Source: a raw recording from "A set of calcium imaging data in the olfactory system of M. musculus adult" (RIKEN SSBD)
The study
The authors used in vivo two-photon GCaMP imaging in adult mice to record sensory neuron cell bodies, their axon terminals in olfactory bulb glomeruli, and mitral/tufted cell dendrites and cell bodies. The collection compares activity during nasal airflow with activity during odors at several dilutions.

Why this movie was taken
It is trial 4 at airflow rate 200 (probably mL/min) in field anterior2, one of repeated trials at rates including 50, 100, 200 and 300. It shows mitral/tufted cell dendrites in glomeruli; the GCaMP variant is not recorded. Both panels show the same 509 x 509 µm field (1.99 µm per pixel). Left: fluorescence in gray, fixed contrast, lightly smoothed. Right: dF/F against the mean of 0-9 s, blurred by 4 µm; black is no change, red +30%, yellow +80%, white +150% or more, blue -25%, cyan -50%. There are 104 frames, 0.429 s apart, covering 0.0-44.2 s of 45 s, as a 3-frame running mean. Airflow times are not recorded; onset at about 13 s is only inferred from sampled trials of the series. There is no motion or bleaching correction, and sniffs cannot be resolved; fast flicker or banding may be aliasing.

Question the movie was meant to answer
Does mitral/tufted dendrite fluorescence in glomeruli change with nasal airflow at this rate and, if so, where, when and in which direction?

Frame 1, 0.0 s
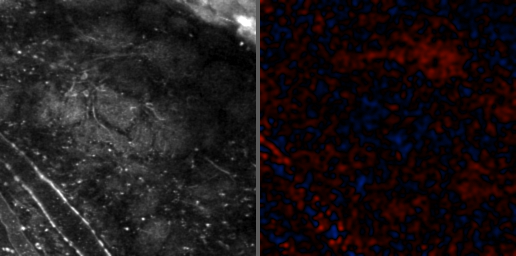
The field lies in the glomerular layer of the olfactory bulb. Each glomerulus is a ball of neuropil where axons of sensory neurons sharing one odorant receptor release glutamate onto the apical dendritic tufts of mitral and tufted cells. GCaMP in these dendrites reports calcium that enters through glutamate receptors and voltage-gated channels, and through back-propagating spikes. Juxtaglomerular interneurons inhibit the tufts and the sensory terminals, so input can raise or lower the signal. In other work, many olfactory sensory neurons respond to air pressure as well as odor, through the same cAMP cascade; this trial asks whether airflow alone reaches the output neurons' dendrites.

The circuit is in its pre-stimulus state, assuming onset near 13 s. Dendritic tufts form rounded, hazy patches, brightest in a central cluster crossed by thin processes, probably dendrites. Resting brightness mixes indicator level with calcium, so it does not rank activity. The tufts are not silent: one dim glomerulus beside the cluster, and a band extending from it, sit modestly (about 8%) above their own 0–9 s mean, while parts of the cluster sit slightly below. This probably reflects spontaneous or breathing-driven input. The tissue has not measurably shifted against its early mean, so the flecks along the large vessel are mostly noise at its bright walls.

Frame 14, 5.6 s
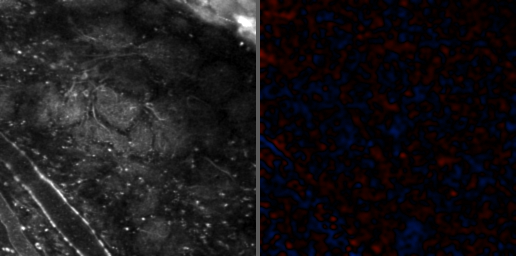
The mitral/tufted tufts are settling into a quiet baseline. The dim glomerulus beside the cluster, raised at the start, loses most of its excess within about a second, dips slightly below its mean near 4 s, and is close to it by 5.6 s. Such a decline fits calcium being cleared, and GCaMP releasing it, after a brief burst of input that began before recording. Because the rise was strongest in one glomerulus, uniform bleaching alone would not explain it, although a small start-of-scan loss could add to it.

Elsewhere the tufts only hover around baseline: the central cluster sits slightly low near 2.6 s, then near or just above its mean, and the isolated glomerulus below it is faintly low at 5.6 s. These swings probably mix weak spontaneous or breathing-linked activity with noise and slight tissue movement. A punctum below the cluster brightens near 4.7 s and is gone by 5.6 s, too brief and small to be a glomerular response. This quiet state is the reference for any airflow effect.

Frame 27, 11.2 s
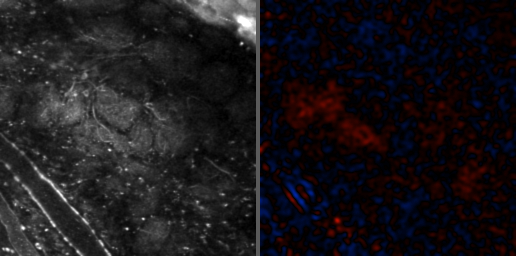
The mitral/tufted tufts leave their quiet state before the inferred airflow onset, in weak bouts that shift between glomeruli. Little rises until 7.3 s. By 8.6 s, part of the central cluster and the dim neuropil beside it brighten; at 9.4 s the large dim glomerulus above the cluster joins, then fades and dips slightly below its mean by 11.2 s. Meanwhile the cluster's left and lower glomeruli build from about 9.4 to 11.2 s, and a dim glomerulus far to the lower right rises faintly. No glomerulus averages more than about +8–10%.

Different glomeruli rising at different times suggests separate bursts of receptor-specific input, probably breathing-driven or spontaneous, with local inhibition perhaps curtailing some; airflow starting earlier than inferred is not excluded. Slow sampling could alias sniff-locked signals into such an apparent sequence. The large vessel widens by about 1 µm from 8 s onward, its walls moving apart while the tissue stays within about 0.2 µm, so the paired changes there look like slow vasomotion rather than tissue movement. An airflow effect must exceed these swings.

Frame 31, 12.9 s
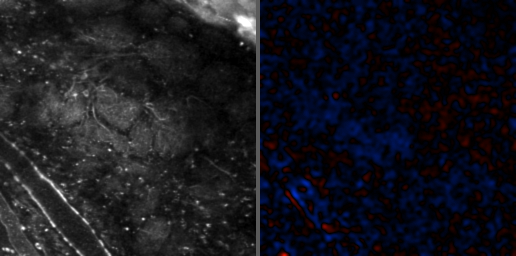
The mitral/tufted tufts end this bout and drop slightly below their early mean. The cluster's lower glomeruli lose most of their excess by 11.6–12.0 s; the left one holds a remnant until 12.0 s, and a weaker rise in the dim glomerulus far to the lower right also fades. This roughly one-second decline fits input stopping, followed by calcium clearance and GCaMP unbinding.

The cluster then undershoots: the small round glomerulus beside the large central one, not raised at 11.2 s, dips first at 12.0–12.4 s, and by 12.9 s the left and lower glomeruli also read about 4–6% low, while the lower right one stays at baseline. Juxtaglomerular inhibition or a lull in tonic sensory input could do this. The tissue has drifted by no more than about 0.2 µm, so a sideways shift is an unlikely cause. Because the reference mean includes spontaneous activity, a quiet tuft can also read slightly negative.

The fall begins before the inferred onset, so it is not yet evidence of suppression by airflow.

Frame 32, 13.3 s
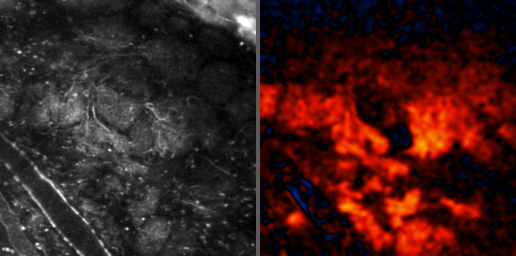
Mitral/tufted tufts in many glomeruli are now strongly excited almost together. Within one frame interval, the glomeruli flanking the central cluster, its lower part and several nearer the large vessel go from near or slightly below baseline to roughly +25–50%, well beyond the earlier bouts. Fine dendrites brighten with them. This abrupt, shared onset recurs within a frame of this time in repeat trials of the field, as a timed airflow should; it fits synchronous glutamate release from many sensory neuron types, probably mechanically driven, although residual odor could contribute. Frame averaging understates the true rise, which is close to a single-frame step.

The excitation is selective: the cluster's large central glomerulus barely changes although its left neighbors, scanned in the same lines, reach about +30%, and the small round one beside it stays near or slightly below baseline. Their receptor inputs may respond weakly or later to flow, or local inhibition may hold them back. The sharp glomerular borders argue against movement or focus shift. The glomeruli away from the vessel show only a weak haze, but their lines are read earlier in each frame, so flow may have started after they were scanned.

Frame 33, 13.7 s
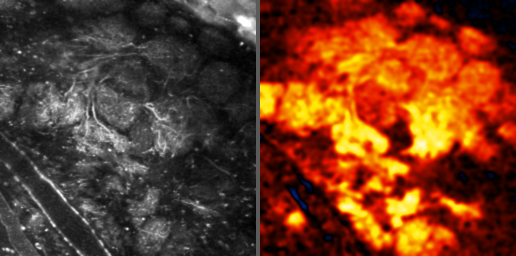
Mitral/tufted tufts across nearly the whole glomerular field are now excited. The glomeruli flanking and below the central cluster, and those nearer the vessel, climb to roughly +70–110%, which fits continued glutamate release and dendritic calcium entry, partly stretched by GCaMP kinetics and frame averaging.

The glomeruli beyond the cluster, away from the vessel, jump from faint to about +40–60%, and their rounded outlines and crossing dendrites now stand out. They lag by close to one frame, but the lag follows the scan lines and shrinks in a repeat trial whose onset fell earlier in the frame. Most of it is therefore scan timing, not less sensitive receptors or later stimulus arrival.

Two delays are more likely biological, because neighbors on the same lines are already strongly active. The large central glomerulus reaches about +30%, so it responds more weakly and later. The small round one is only at about +8%. Slower or weaker input could explain this, as could inhibition driven by the neighbors, and out-of-focus neighbor signal may account for part of its small gain. A dim glomerulus far to the lower right, active in the pre-stimulus bout, is hardly excited.

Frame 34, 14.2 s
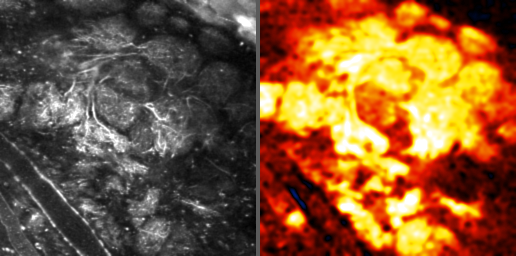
Almost all mitral/tufted tufts are now strongly driven. Glomeruli beyond the cluster, away from the vessel, roughly double to about +80–110%, while the early group slows as it approaches or passes +120%, with the lower right of the cluster and a patch near the vessel around +140%. The apparent catching up is mostly a scan effect: three-frame averaging turns a step into a ramp, and the lines away from the vessel started that ramp one frame later.

The dendritic shafts linking the cluster to the upper glomeruli brighten as strongly as the tufts, which suggests that calcium entry extends beyond synaptic sites, probably through back-propagating spikes and voltage-gated channels.

Selectivity persists: the large central glomerulus reaches only about +45%, and its small round neighbor about +27% and still rising, so it is excited late rather than silent, unless neighboring haze contributes. Slow or weak receptor input and local inhibition remain possible. The dim glomerulus far to the lower right stays near +6%, no more than the haze around it, arguing against a uniform brightness shift.

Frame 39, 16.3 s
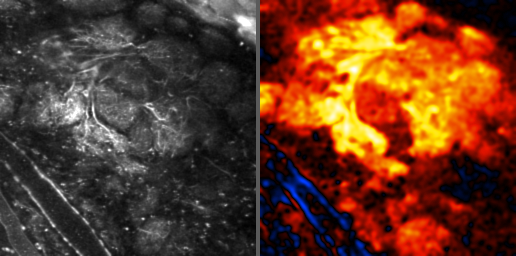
The mitral/tufted response peaks and then decays at rates that differ between glomeruli. Most tufts gain a little more until about 14.6 s, especially in the upper glomeruli, which reach or pass +120%. The small round glomerulus peaks last, near +43% at 15.0 s; its delay recurs in repeat trials. Tufts nearest the vessel then fade fastest, from about +60–130% to roughly +10–40% by 16.3 s, and the far-left and far-right glomeruli fall to about +45–60%. The lower cluster holds about +70–75%, the upper-left glomeruli +75–90%, and the bright left glomerulus and linking shafts near +115%.

Glomeruli sharing one indicator yet decaying so differently suggests that input is fading in some and persisting in others. Sensory neuron adaptation or presynaptic inhibition could explain the decline. The large central glomerulus slips back to about +30%.

The walls of the large vessel begin to move apart, from about 45 to 47 µm, while the tissue shifts by well under 1 µm. This is a real dilation, probably activity-driven hyperemia, as in odor-stimulated bulb (PMC6405955). The dim glomerulus far to the lower right falls just below baseline inside brighter surroundings.

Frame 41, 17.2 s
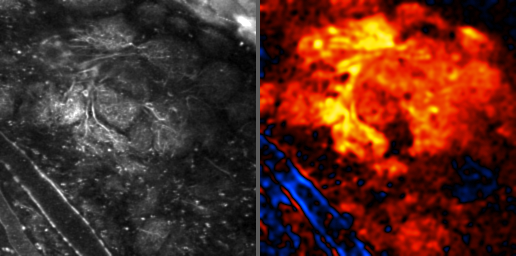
The mitral/tufted tufts keep losing calcium signal, and the early uniform excitation is turning into a graded pattern. The lower right glomerulus of the cluster falls from about +73% to +42% in 0.9 s, the lower cluster from about +71% to +43%, and the glomeruli beyond it sink to about +35–45%. The bright left glomerulus, the upper-left tufts and the linking shafts also fade, but keep about +80–85%. This fits sensory input weakening unevenly. With the GCaMP variant unknown, the fastest declines could be little more than calcium clearance and indicator unbinding, while slower ones suggest residual input.

The large central glomerulus stays near +30%, so its contrast with its neighbors shrinks, and its small round neighbor returns toward baseline at about +8%.

The dim glomerulus far to the lower right keeps its outline at about -3% although the neuropil around it is slightly raised. Local inhibition or lost tonic input is plausible there. The large vessel keeps widening, to about 48 µm, so signal loss now extends across the tissue its walls have left.

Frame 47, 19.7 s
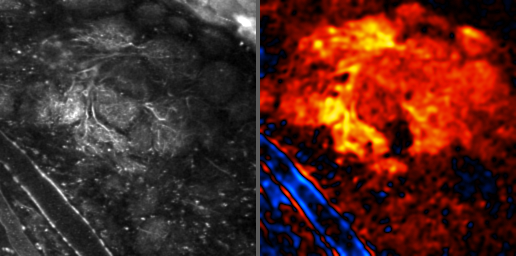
The mitral/tufted response is shifting from a general decay to a slower, uneven plateau. About 6 s after the surge, the bright left glomerulus, the upper-left tufts and the linking shafts still hold roughly +60–80% and the lower cluster about +50%, so sensory input probably continues at a reduced level.

Neighboring tufts briefly move in opposite directions. The cluster's lower right glomerulus rebounds from about +38% to +55% by 18.5–19 s, while the large central glomerulus dips to about +13% at 18.0–18.5 s. Both changes then largely reverse. The small round glomerulus between them has returned to baseline and stays there. A renewed burst of receptor-specific input, with lateral inhibition of neighbors through juxtaglomerular interneurons, could explain this; independent input changes or aliased breathing could too. The rebound shows that decay was not simply indicator unbinding there.

The isolated glomerulus below fades from about +26% to +11%, as its drive apparently wanes. The dim glomerulus far to the lower right stays about 2–4% below baseline. The large vessel reaches its greatest width, near 51 µm at about 18.5 s, some 5 s after the surge, as expected of a slow vascular response.

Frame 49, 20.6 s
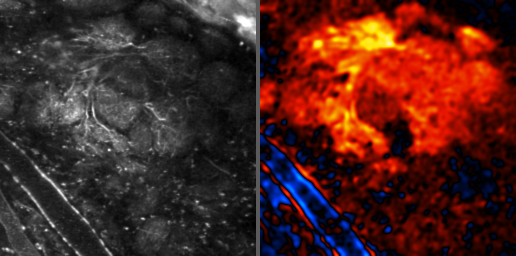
The mitral/tufted plateau is splitting: the lower cluster loses drive while the upper-left glomeruli hold. The cluster's bright left glomerulus falls from about +80% to +50% and the lower tufts from about +50% to +30%, whereas the upper-left tufts rise slightly to about +75% and the small upper-right glomerulus stays near +40%. Since bleaching or a uniform focus shift should not spare these tufts, sensory input probably persists there while it wanes below, through receptor-specific adaptation, presynaptic inhibition or a slow fluctuation of the input. The upper linking shafts hold near +63% while the lower tufts fade, perhaps because some serve the still-active upper glomeruli.

The large central glomerulus slips to about +17% as its lower right neighbor also weakens. This shared decline gives no sign of the opposing changes seen earlier, so it does not strengthen the case for lateral inhibition between them. The small round glomerulus stays within noise of its baseline, neither excited nor clearly suppressed, although active tufts surround it.

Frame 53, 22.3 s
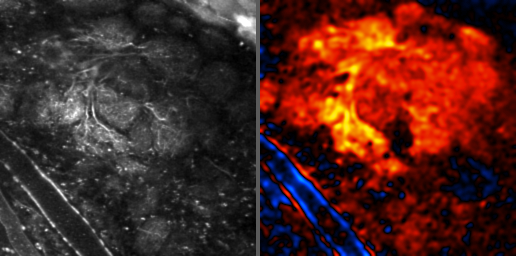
The mitral/tufted plateau reverses its recent split: drive returns to the lower cluster while it wanes in the upper glomeruli. From about 21.0–21.5 s, the lower cluster climbs from about +30% to +45% and its bright left glomerulus from +50% to +70%, and a small patch of neuropil just below brightens too. Over the same period, the upper-left tufts slip from about +75% to +58%, and the small upper-right glomerulus fades. A rise needs new calcium entry, so the lower cluster's earlier loss was not simply lasting adaptation. Its input probably waxes and wanes, perhaps with breathing during continued flow, although aliasing could shape this slow rhythm.

The large central glomerulus recovers to about +25% alongside its strongly active neighbor, which weakens the case for simple lateral inhibition between them; the small round one stays at baseline. The large vessel remains dilated near 49 µm and barely changes, so neither focus nor blood volume is a likely cause of the exchange.

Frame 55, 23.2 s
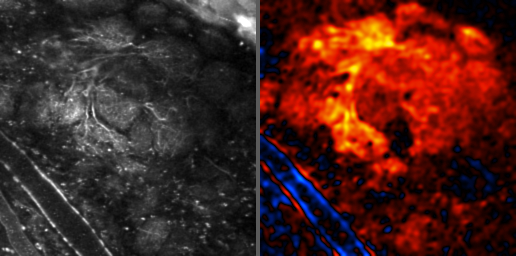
The mitral/tufted tufts swap again: calcium falls through the cluster while the upper glomeruli regain some. The lower cluster slips from about +46% to +36% and its bright left glomerulus from +70% to +54%, the lower right glomerulus drops from about +36% to +23%, and the large central one returns to about +18%. The small round glomerulus remains at baseline. Meanwhile the upper-left tufts climb back from about +58% to +65%, the small upper-right glomerulus at most holds, and the isolated one far below rises slightly to about +19%.

This fits sustained airflow-related drive with a slow modulation on top. Comparable swings occur at other moments in repeat trials, so they are not locked to the stimulus. True waxing of receptor-specific input is possible, but breathing near the 2.3 Hz frame rate could alias into a swing lasting seconds, and line-by-line scanning would give different parts of the image different phases. The central glomerulus falling with its lower right neighbor again gives no sign of lateral inhibition between them. The vessel changes little, so a focus shift remains unlikely.

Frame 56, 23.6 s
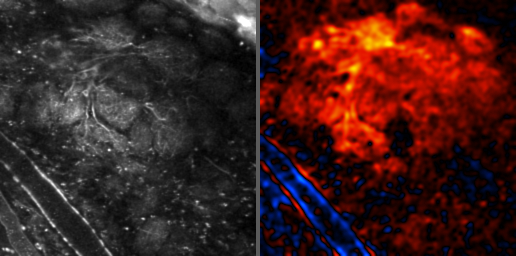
Mitral/tufted drive withdraws abruptly from the lower field, while the large central glomerulus goes the other way. In one frame interval the lower cluster falls from about +36% to +22%, its lower right glomerulus to about +14%, the bright left one from +54% to +35%, and the isolated glomerulus far below to +10%. The upper-left tufts lose only a little and stay near +57%. This unevenness cannot be read as receptor-specific: lines toward the vessel are scanned later in each frame, so a drive that stops mid-frame would leave the upper glomeruli apparently spared.

The large central glomerulus recovers from about +18% to +24% although its left neighbors, on the same scan lines, are fading. Release from lateral inhibition could do this, but so could a receptor-specific input with its own timing. The gain is small, yet in repeat trials too this glomerulus keeps its signal as its neighbors drop. The small round glomerulus stays at baseline and gains nothing, so any such release would be selective.

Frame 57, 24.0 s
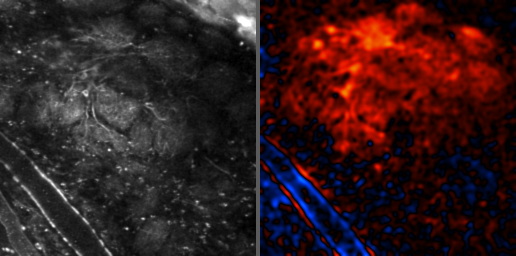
Mitral/tufted tufts now lose calcium across nearly all the responding glomeruli, so the swaps of the last few seconds have given way to a shared decline. In one frame interval the lower cluster drops from about +22% to +10%, its lower right glomerulus approaches baseline, and the upper-left tufts fall from about +57% to +41%. The large central glomerulus keeps about +20%, already above the lower cluster.

Such a common fall suggests that drive is dropping in many receptor channels at once. It comes about 10 s after the surge and recurs at the same time in repeat trials at this rate, so it is very probably the end of airflow rather than a trough of the slow modulation, which varies between trials.

The upper tufts and linking shafts, at about +35–40%, seem to outlast the lower tufts, but this repeats the scan-line order of the onset and need not be biological. A cell body where the shafts meet, just above the cluster, brightens while everything around it fades. The dim glomerulus far to the lower right stays near -2%.

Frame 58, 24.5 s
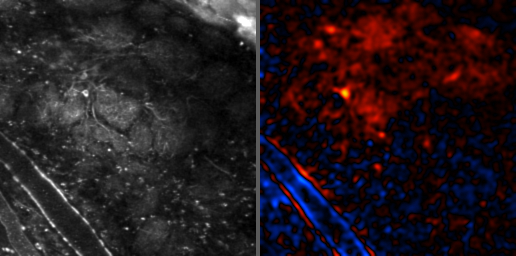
Mitral/tufted drive collapses across the field as airflow very probably ends. In one frame interval the upper-left tufts fall from about +41% to +18%, and the cluster's left and lower tufts to roughly +2–7%. The fall probably combines fading glutamate release, calcium clearance and GCaMP unbinding, and frame averaging blurs its true start. The upper linking shafts drop with the upper-left tufts, which are scanned in nearly the same lines, so this shared timing does not prove that they serve those glomeruli.

The large central glomerulus loses least, staying near +15%, so the cluster's weakest strong-phase responder now outlasts its neighbors, as it does in repeat trials. Disinhibition or a slower receptor input could explain this.

The cell body where shafts meet above the cluster reaches about +70%. It has a dark nucleus and its own processes at rest, so it is a real neuron, probably a tufted cell among the glomeruli, and it fires at this moment in every repeat trial at this rate. Offset responses are known in juxtaglomerular neurons (PMC3578271). Faintly negative neuropil now appears below the cluster, where inhibition, reduced tonic input or blood in the still widened vessel could contribute.

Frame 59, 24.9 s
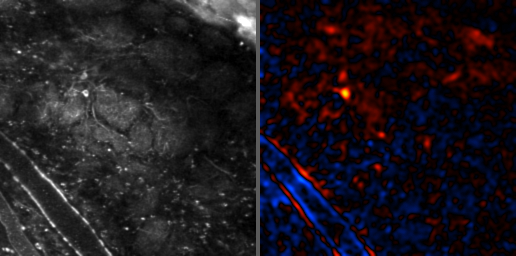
Mitral/tufted tufts across the field are now close to their pre-stimulus calcium level, which supports airflow offset over a passing trough. The upper-left tufts fall from about +18% to +6% and the linking shafts fade with them. The small far upper-right glomerulus keeps about +15%. With frame averaging, this last decline could be mostly calcium clearance and GCaMP unbinding.

The large central glomerulus drops from about +15% to +6%, so it outlasted its neighbors only briefly.

The cell body above the cluster stays near +70% as the tufts fade, and a second one just above it rises to about +25%. The pair becomes active at this time in every repeat trial at this rate, but much less at lower rates, so they behave as offset cells: neurons perhaps released from inhibition that sustained flow imposed. Slight movement could not reproduce that.

Faintly negative neuropil, about 3–6% below the mean, now covers the tissue below the cluster and the isolated glomerulus, while the lower right glomerulus merely returns to baseline. Post-stimulus inhibition or reduced tonic input fits, but the large vessel is still about 3 µm wider than before the surge, so blood absorption is an alternative.

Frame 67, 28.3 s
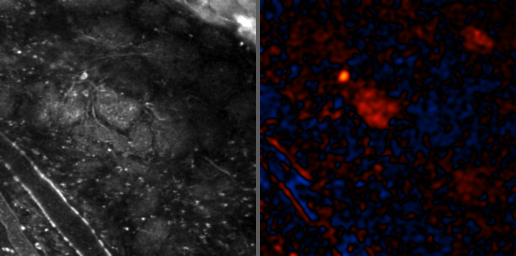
Most mitral/tufted tufts are now quiet, but the large central glomerulus, a weak responder during airflow, is excited again. It stays near +8–10% until 27.0 s and then doubles to about +16%, so this is new calcium entry rather than slow clearance. Its sharp borders argue against movement. The same rebound follows offset in every repeat trial at this rate and is much smaller at lower rates, so it is a delayed consequence of strong flow rather than a chance spontaneous bout; release from inhibition is the simplest explanation. The small far upper-right glomerulus stays near +14%. The dim one far to the lower right, slightly suppressed during airflow, rises to about +5–7% from 27.0 s, which also fits release.

The two cell bodies take turns: the lower fades to about +15–20% by 27–28 s, while the upper reaches about +50% by 26.2 s and stays raised. This order recurs in repeat trials, so they are two neurons firing in succession, probably juxtaglomerular.

The faint negativity below the cluster lasts until about 27 s and then weakens, as post-stimulus inhibition might, but the vessel returns to its pre-surge width of about 45 µm alongside it.

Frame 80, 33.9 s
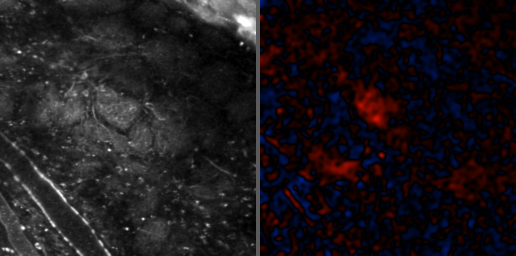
The mitral/tufted tufts have left the shared airflow response for a few slow, separate rises. The large central glomerulus peaks near +20% around 29.2–31.3 s and then eases to about +10–15%. Holding this long needs continued calcium entry, so its input or excitability probably stays raised. From about 30.0 s, a patch of neuropil between the cluster and the large vessel builds to roughly +15% by 33.0 s, the dim glomerulus far to the lower right holds about +5–8%, and the small far upper-right one fades away. The vessel has recovered its width, so movement there is not the cause.

The bright left glomerulus dips about 5% below baseline from 30.0 s and nearly recovers by 33.9 s. Inhibition from its active central neighbor is possible, but the dip starts well after that neighbor rises, so reduced tonic input fits too.

The upper cell body peaks near 29.2 s and is almost back to baseline by 32.2 s while the central glomerulus stays active, so its firing does not simply follow that glomerulus. Similar late rises in the central glomerulus, the near-vessel patch and the dim glomerulus follow airflow in repeat trials, which favors delayed aftereffects over spontaneous activity.

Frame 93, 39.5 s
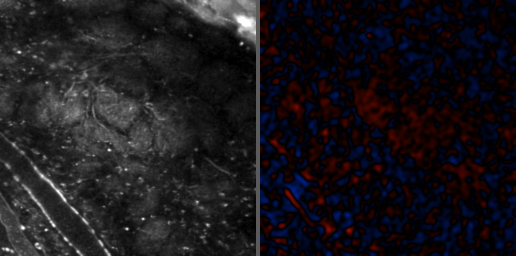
The late mitral/tufted rises are winding down, with one brief shared resurgence on the way. The large central glomerulus eases to about +7% by 35.6 s, recovers to roughly +13–14% at 36.5–37.3 s, then fades to about +6%. The dim glomerulus far to the lower right goes from about +5% to +8–9% with it, then falls close to baseline by 38.6 s. A breath or sniff driving both receptor inputs could explain this, although aliasing could too. The patch near the large vessel mostly declines without a comparable rebound, which argues against a uniform brightness change.

The upper cell body brightens again to about +20% at 36.9 s and fades by 38.6 s. This suggests that it sometimes shares drive with the central glomerulus, despite their earlier separation.

By 39.0–39.5 s, the small round glomerulus, unresponsive for most of the airflow, rises to about +5–7%, and its lower right neighbor follows faintly, perhaps a weak spontaneous bout. The slow fading of the central glomerulus over about 10 s, also seen in repeat trials, fits a decaying aftereffect of airflow more than renewed airflow excitation.

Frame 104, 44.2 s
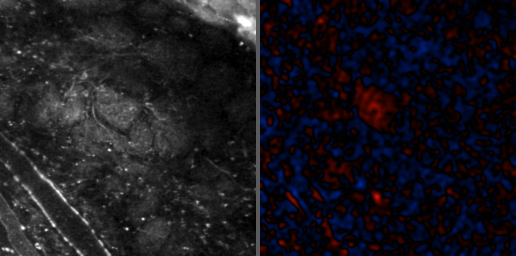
The large central glomerulus completes its decline and then shows a slight new rise. Its mitral/tufted tufts hold near +5% until 41.2 s, approach baseline (about +2%) by 42.1–42.5 s, and climb to only about +8% by 44.2 s, when most other glomeruli lie at or faintly below baseline. The rise follows the glomerular outline and the vessel is steady, which argues against movement. Renewed calcium entry after near-complete recovery favors recurring, receptor-specific input, perhaps breathing-driven, like the bouts before the stimulus, which were of similar size in this glomerulus. Its excitability could remain raised, but repeat trials have little signal left here by this time.

The faint rise in the small round glomerulus and its lower right neighbor at 39.0–39.5 s is gone by 40.3 s. The dim glomerulus far to the lower right is barely raised near 41–42 s and fades as the central one recovers, so their earlier shared timing was not lasting. The upper cell body brightens weakly, by about 10–12%, at 42.5–43.3 s.

The broad excitation of the presumed airflow period does not return.

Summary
Sensory neurons sharing one odorant receptor excite mitral/tufted tufts within a glomerulus, while juxtaglomerular interneurons adjust that drive; GCaMP follows the resulting dendritic calcium. Before stimulation, tufts showed only weak, shifting bouts (about 8.6–12.0 s, at most about +10%). At 13.3–13.7 s nearly all responsive glomeruli were excited; the apparent lag of the upper ones is mostly line-scan timing. Most peaked near 14.6 s, many at or above +120%; linking shafts brightened too, probably through spikes. The large central glomerulus responded more weakly (about +53%) and slightly late, and its small round neighbor later still (about +43% at 15.0 s).

Excitation then decayed unevenly. Tufts near the large vessel faded within about two seconds, while the bright left and upper-left glomeruli held an uneven plateau that waxed and waned from about 18 to 23 s, perhaps breathing-related or aliased. Meanwhile the vessel dilated. Calcium fell across the field at about 23.6–24.9 s, very probably at airflow offset. Two cell bodies above the cluster then fired in succession, and from about 27 s the central glomerulus and a few dim areas showed a small, slowly fading rebound.

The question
Yes for this field. Mitral/tufted dendrite fluorescence rises across most glomeruli in the cluster, above it and nearer the vessel. It surges at 13.3–14.6 s, persists at a reduced, uneven level, and collapses at about 23.6–24.9 s. Sharp glomerular borders and weak neighbors exclude movement or a uniform brightness shift. Flow times are not recorded, but three repeat trials at this rate show the same surge and collapse times, which a chance sniff would not. Single trials at 100 and 50 have an early surge of similar size but a smaller or absent plateau: at 18–21 s the upper-left tufts hold +72–74% in four trials at 200, about +41% at 100 and +3% at 50. The sustained part therefore seems to depend on rate; the onset surge does not. Without a no-flow control, residual odor or a valve-linked response at onset remains possible. Decreases are small: a dim glomerulus far to the lower right sits about 1–4% below baseline during flow in all six trials examined, so weak suppression there is likely but minor.

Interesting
1. The large central glomerulus responds weakly during the surge, outlasts its neighbors at offset, and rebounds to about +20% at 29–31 s. The rebound (mean 15–17% at 27–32 s) recurs in all four trials at this rate and is only 6% and 3% at 100 and 50. Its surge also shrinks from trial 1 to trial 4 (about +74% to +46%), while the upper-left tufts stay near +113–126%, so part of its weakness may be adaptation across trials. Release from inhibition built up during flow is a likely but unproven cause. Respiration recording with local GABA receptor block would test it.

2. Two neurons above the cluster fire after offset, the lower first (about +70% at 24.9 s) and the upper next (about +55% at 29.2 s). The same sequence follows flow in all four trials at 200, and is weak at 100 and 50. Offset-responding juxtaglomerular neurons are known for odors (PMC3578271); here they may be tufted cells signalling the end of sustained flow. Confidence in the pattern is good, in cell type low. Varying flow duration, with post hoc identification, would test it.

3. The large vessel widens from about 45 to 51 µm, peaking near 18.5 s and recovering by about 28 s. Its walls move in opposite directions while tissue drift stays below 1 µm. Dilation recurs in every trial and is smaller at 100 (about 47 µm) and 50 (about 46 µm), so it probably reflects activity-driven hyperemia, as seen with odors (PMC6405955). Vessel type is unknown. Labelled plasma and a calcium-insensitive fluorophore would separate it from absorption effects on nearby glomeruli.

